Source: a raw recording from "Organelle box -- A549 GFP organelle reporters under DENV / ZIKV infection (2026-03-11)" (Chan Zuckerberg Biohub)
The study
Live human lung adenocarcinoma A549 cells, each well carrying one GFP-tagged organelle marker, were imaged in 3D every 6 h on a spinning-disk confocal, either uninfected (two wells) or infected with dengue or Zika virus. The collection allows organelle reporters and label-free cell structure to be compared across these conditions.

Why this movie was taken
It is one of 9 fields of the Zika well (D3) for this marker, not chosen for its content. Left: GFP-tagged PNPLA2, a marker for lipid droplets, as a maximum projection that may not span the cells' whole depth (gamma 0.7; the brightest parts can saturate). Right: label-free phase reconstructed from brightfield, one plane. Four frames, at 0, 6, 12 and 18 h after the first; 0.353 µm per pixel. Filming began an unspecified few hours after virus was added; the dose is not given. No channel shows which cells are infected. Contrast is fixed across this marker's movies; bleaching, drift and focus are uncorrected. Cells can move, divide or detach unseen between frames. Fields of one well may overlap and are not independent replicates.

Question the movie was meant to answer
In a well given Zika virus, do the PNPLA2-GFP signal and the cells' number, shape and texture change over 18 h, and if so how?

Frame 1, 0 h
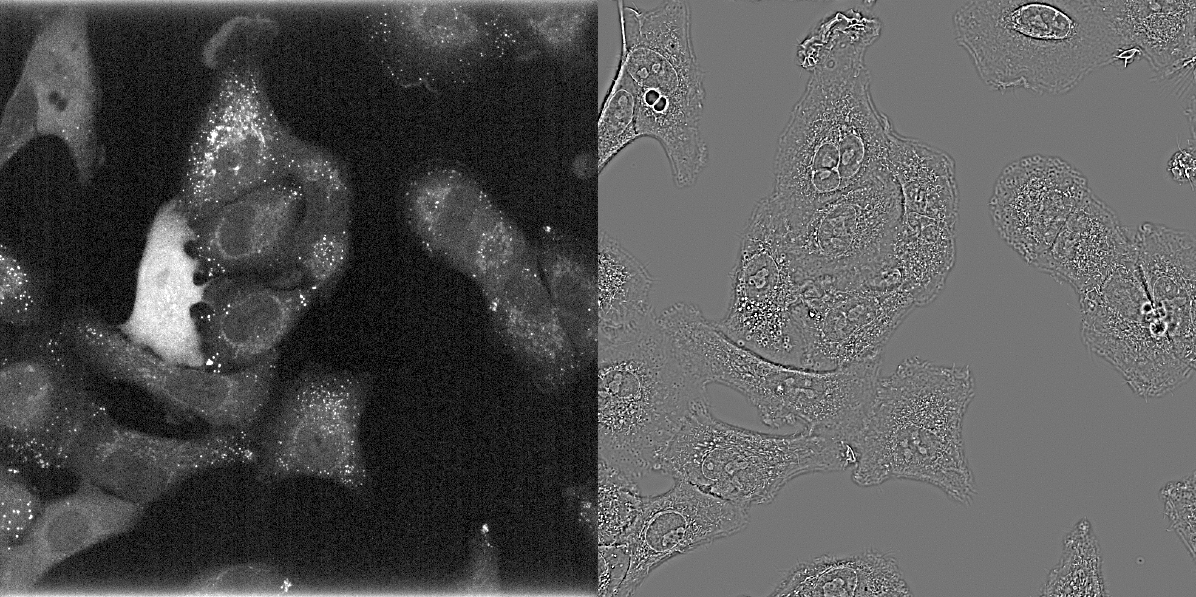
These A549 cells are lung epithelial cancer cells carrying GFP on PNPLA2 (ATGL), the lipase that starts triglyceride breakdown at the surface of lipid droplets. Droplets bud from the ER and store neutral fat, and PNPLA2 moves between them, the ER and a soluble pool, so its puncta report where lipase gathers rather than how much fat a cell holds. Zika virus replicates on remodelled ER membranes, and flaviviruses are known from other work to draw on droplet lipids. The experiment asks whether the lipase's distribution and the cells themselves change as infection proceeds.

At this first time point, already some hours after virus was added, the cells are mostly flat, spread and attached, in loose clusters with open space between them, and there is no widespread rounding or detachment. PNPLA2 varies greatly from cell to cell. Many cells carry scattered puncta, probably droplets, out to their margins, and one, with three nuclei visible in phase, has them densely packed around its nuclei. Two cells beneath it show faint perinuclear rims, consistent with an ER pool. One neighbour is filled with intense, diffuse signal that would hide all but the brightest puncta, probably from high expression. A separate cell at the edge of the field holds two clear round bodies about 4 µm across that exclude PNPLA2, probably vacuoles. Without an infection marker, none of these differences can be assigned to Zika.

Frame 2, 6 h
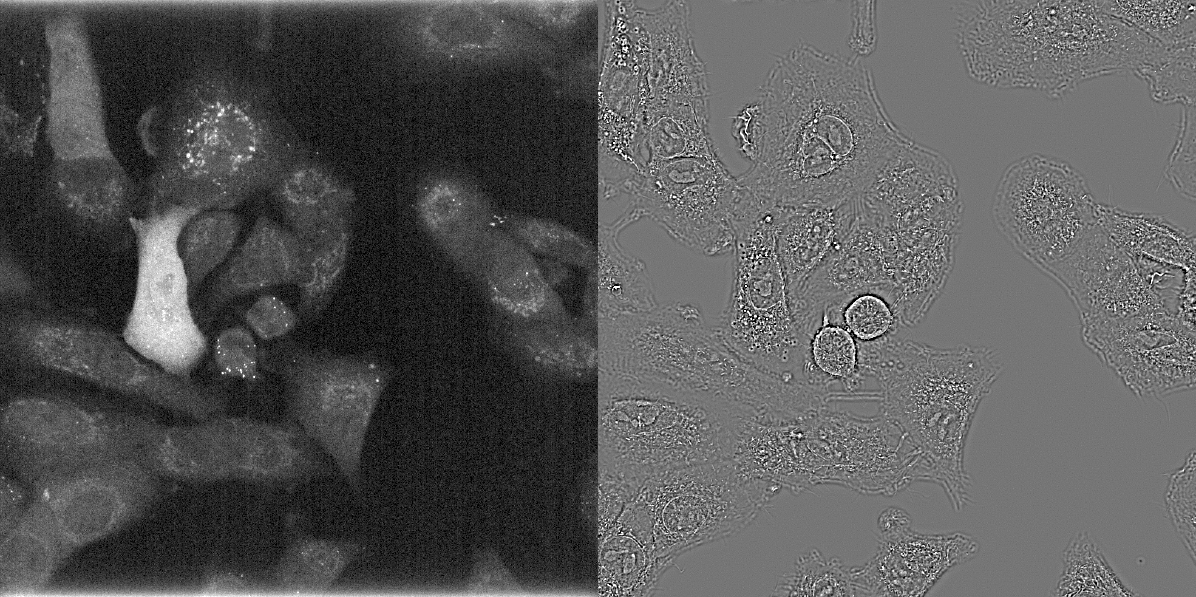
PNPLA2 has left most of its puncta, especially those near cell margins, leaving mainly diffuse and faint reticular perinuclear signal. Punctum density per cell area falls by about two-thirds or more. In the multinucleate cell about 120 puncta become about 75, and those once scattered through its upper arm have given way to a group around the nuclei, as the cell retracts that arm and spreads. Droplets may be shrinking, clustering or merging, or the lipase may be returning to the ER and soluble pool. A focal shift could hide some peripheral droplets. The drop is not simply what these cells do with time, since punctum density fell by a tenth at most in three fields of the uninfected wells over the same 6 h, and it also fell in two other fields of this Zika well. That ties the loss to this well, though not to infection of any particular cell.

Two similar-sized round cells now sit together where one of the rimmed cells of 0 h lay. They are probably its daughters after a recent division, though mitosis itself was missed and early death is not excluded. Both keep sharp puncta, so droplet-like lipase foci persist there. The high-expressing cell stays attached and its notched border has smoothed. Most cells remain spread, and some have moved into the gap beside the cluster, so there is no widespread cytopathic effect.

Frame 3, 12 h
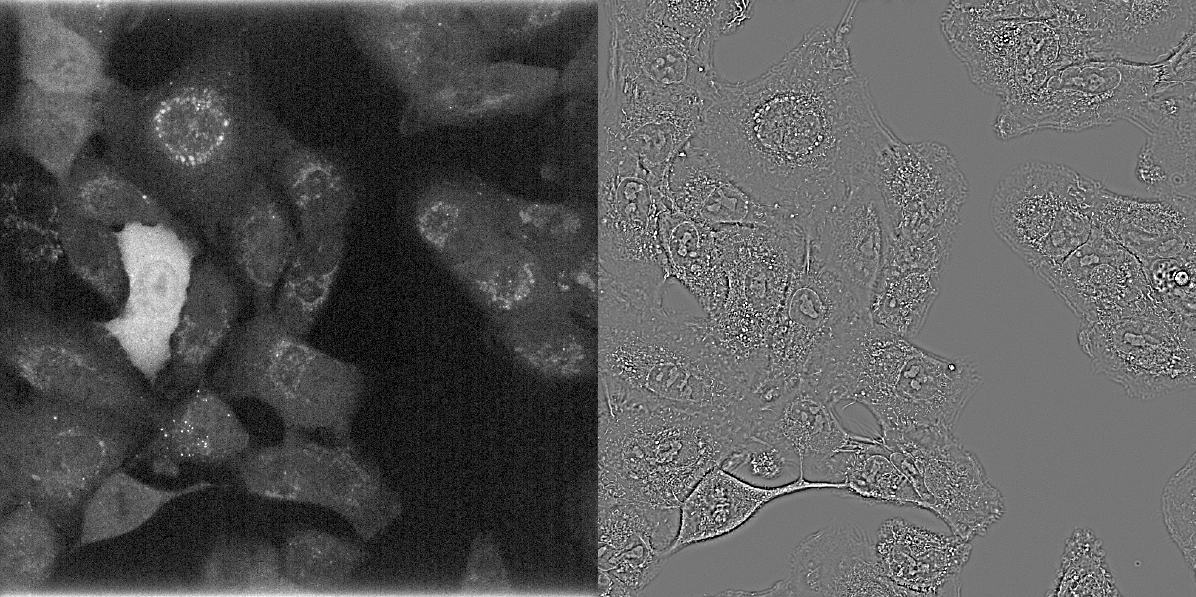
PNPLA2 foci now form tighter and more distinct perinuclear arrangements, while the loss of scattered puncta has largely levelled off. In the multinucleate cell the foci line a narrow rim around the nuclear region, with the outermost tenth drawn in from about 17 to 14 µm from the centre of the group. The individual foci look coarser and are matched by a ring of granules in phase, which strengthens the reading of these puncta as lipid droplets. In the separate cluster across the gap, the juxtanuclear clumps already present at 6 h sharpen into clearer rings. Inward transport along microtubules is a plausible cause, as is local droplet growth or ER enrichment. Flaviviruses remodel perinuclear ER, but cells in the uninfected wells also carry perinuclear rims and clusters, so the pattern does not identify infection.

The rounded pair is gone. A spread cell with similarly sharp puncta lies nearby and is probably one re-attached daughter, which favours division over death; the other cannot be traced confidently. Beside it, a narrow cell with little punctate signal has a long, thin process, perhaps from migration or partial retraction, and a small compact, granular body next to it may be a dead remnant. The high-expressing cell keeps its length of about 50 µm and stays bright and attached, but one end has drawn to a point. Most cells stay spread, so widespread cytopathic damage is still absent.

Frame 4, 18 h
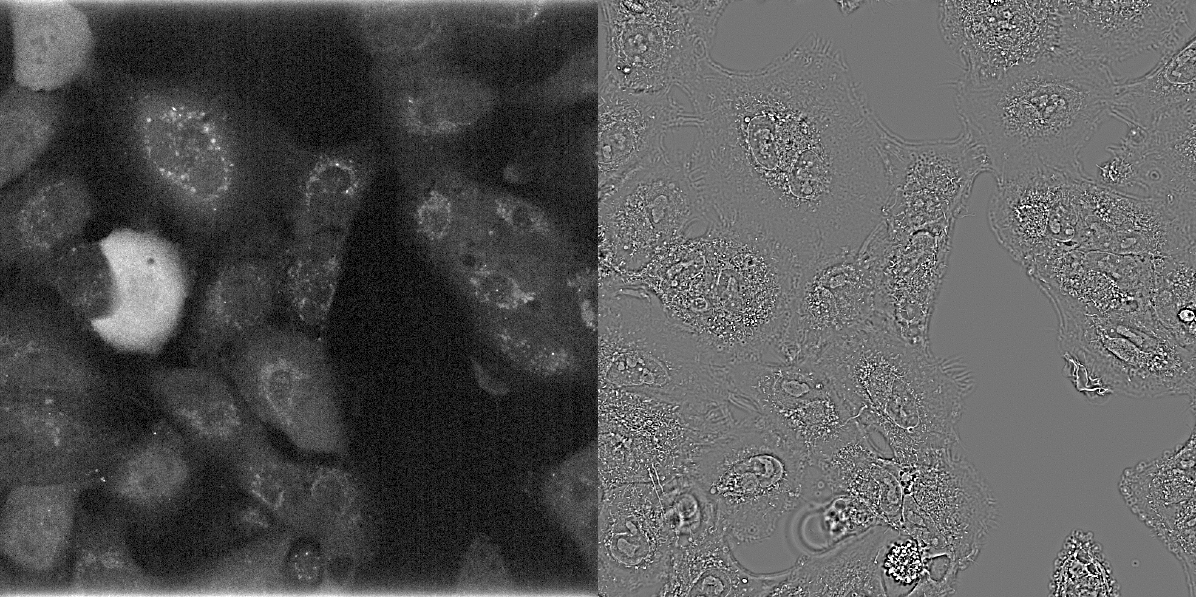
The multinucleate cell keeps PNPLA2 at droplet-like foci around its nuclei, but the tight 12 h rim has loosened into a longer, less even oval as its nuclear region stretched, with granules now lying between two of its nuclei. Inward gathering was therefore not progressive there. Perinuclear rings persist in the cluster across the gap, suggesting that this arrangement is fairly stable. Scattered puncta have not returned across the field.

The high-expressing cell has shortened from about 50 to 40 µm, lost its pointed end and curves around a neighbour, perhaps through weaker adhesion or greater cortical tension. It holds its diffuse signal, so gross membrane rupture is unlikely. One small void in it, and one in the cluster across the gap, may be vacuoles. The dark spots in the bright cell at the upper edge lie over its nucleoli, so they are not vacuoles. Zika can vacuolate cells, but so few voids prove nothing, and one cell already held two at 0 h.

More and larger compact, granular bodies lie at the base of the main cluster, probably dying cells or their remnants. Two are out of focus and probably sit above the cell layer. A third lies where a contracted, coarsely granular cell was at 12 h and keeps PNPLA2 puncta, so it is probably that cell rounding up. Most cells remain spread, and the clusters now touch, so damage is at most local. A rounded, blistered body also occurs in an uninfected field, so it cannot be attributed to Zika.

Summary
PNPLA2 (ATGL) begins triglyceride breakdown at lipid droplets and also occupies the ER and a soluble pool, so its puncta show where lipase gathers, not how much fat is stored or burned. At 0 h, many A549 cells carried scattered puncta, while others had faint perinuclear rims or diffuse signal. By 6 h, punctum density had fallen by about two-thirds or more, and diffuse and reticular signal stood out; little further was lost by 12 h. The multinucleate cell drew its remaining foci into a tight perinuclear rim of coarser foci at 12 h, matched by granules in phase. At 18 h that rim had loosened, while perinuclear rings persisted in the cluster across the gap.

The cells stayed mobile and mostly attached, and their clusters met by 18 h. A rounded pair at 6 h was probably a recent division. The high-expressing cell shortened and became crescent-shaped between 12 and 18 h but kept its signal. Compact, granular bodies, one small at 12 h and several at 18 h, suggest local death or debris.

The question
The movie answers partly. PNPLA2 puncta were lost mainly between 0 and 6 h, and what remained was more perinuclear, unevenly between cells and not steadily in the multinucleate one. Three fields of the uninfected wells kept most of their puncta per cell area over 18 h, whereas this and two other fields of the Zika well lost more than half. Bleaching is an unlikely cause, since diffuse signal dimmed about equally in both groups; a focus difference between wells is not fully excluded. Perinuclear rims also occur in uninfected cells. The area covered by cells rose from about 55% to 70% by 12 h and then stalled, while the uninfected fields kept filling; coverage is not a cell count. Most cells kept a spread shape, and phase granules gathered around some nuclei. Punctum loss is therefore associated with the Zika well, but there is only one such well, its fields are not independent, and infected cells are unmarked, so the movie does not show that Zika caused it. In A549 cells infected at one infectious unit per cell, impedance began to fall at about 24 h (PMC9431523), so later damage could follow.

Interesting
1. The puncta were lost early in the Zika well but not in the uninfected ones. Confidence is high that the fields differ, low on cause. Zika lowers droplet number in Huh-7 liver cells (PMC7381349) but raises droplets and lowers ATGL in neural cells (PMC9992922), so lost puncta could mean fewer droplets or lipase leaving them. Lipid dye with viral antigen staining across replicate wells would separate these.

2. The high-expressing cell shows no clear PNPLA2 puncta, at most one speck at 6 h. Excess lipase may have depleted its droplets, or diffuse signal may hide all but the brightest, and phase granules cannot decide. Confidence is low. A neutral-lipid dye, with and without a human ATGL inhibitor, would separate these.

3. PNPLA2 forms a perinuclear rim in the multinucleate cell that tightens and then loosens within 12 h. The change is clear; its cause is not. Reversible droplet transport, merging or nuclear rearrangement could explain it. Imaging lipid dye and an ER marker every few minutes, with microtubules disrupted in some wells, would test this.

4. The rounded pair kept sharp puncta while most neighbours had lost theirs. Droplets may persist through division, or rounding may simply concentrate them in the projection. Confidence is moderate for division, low for a droplet effect. Faster imaging with DNA and lipid dyes would tell.

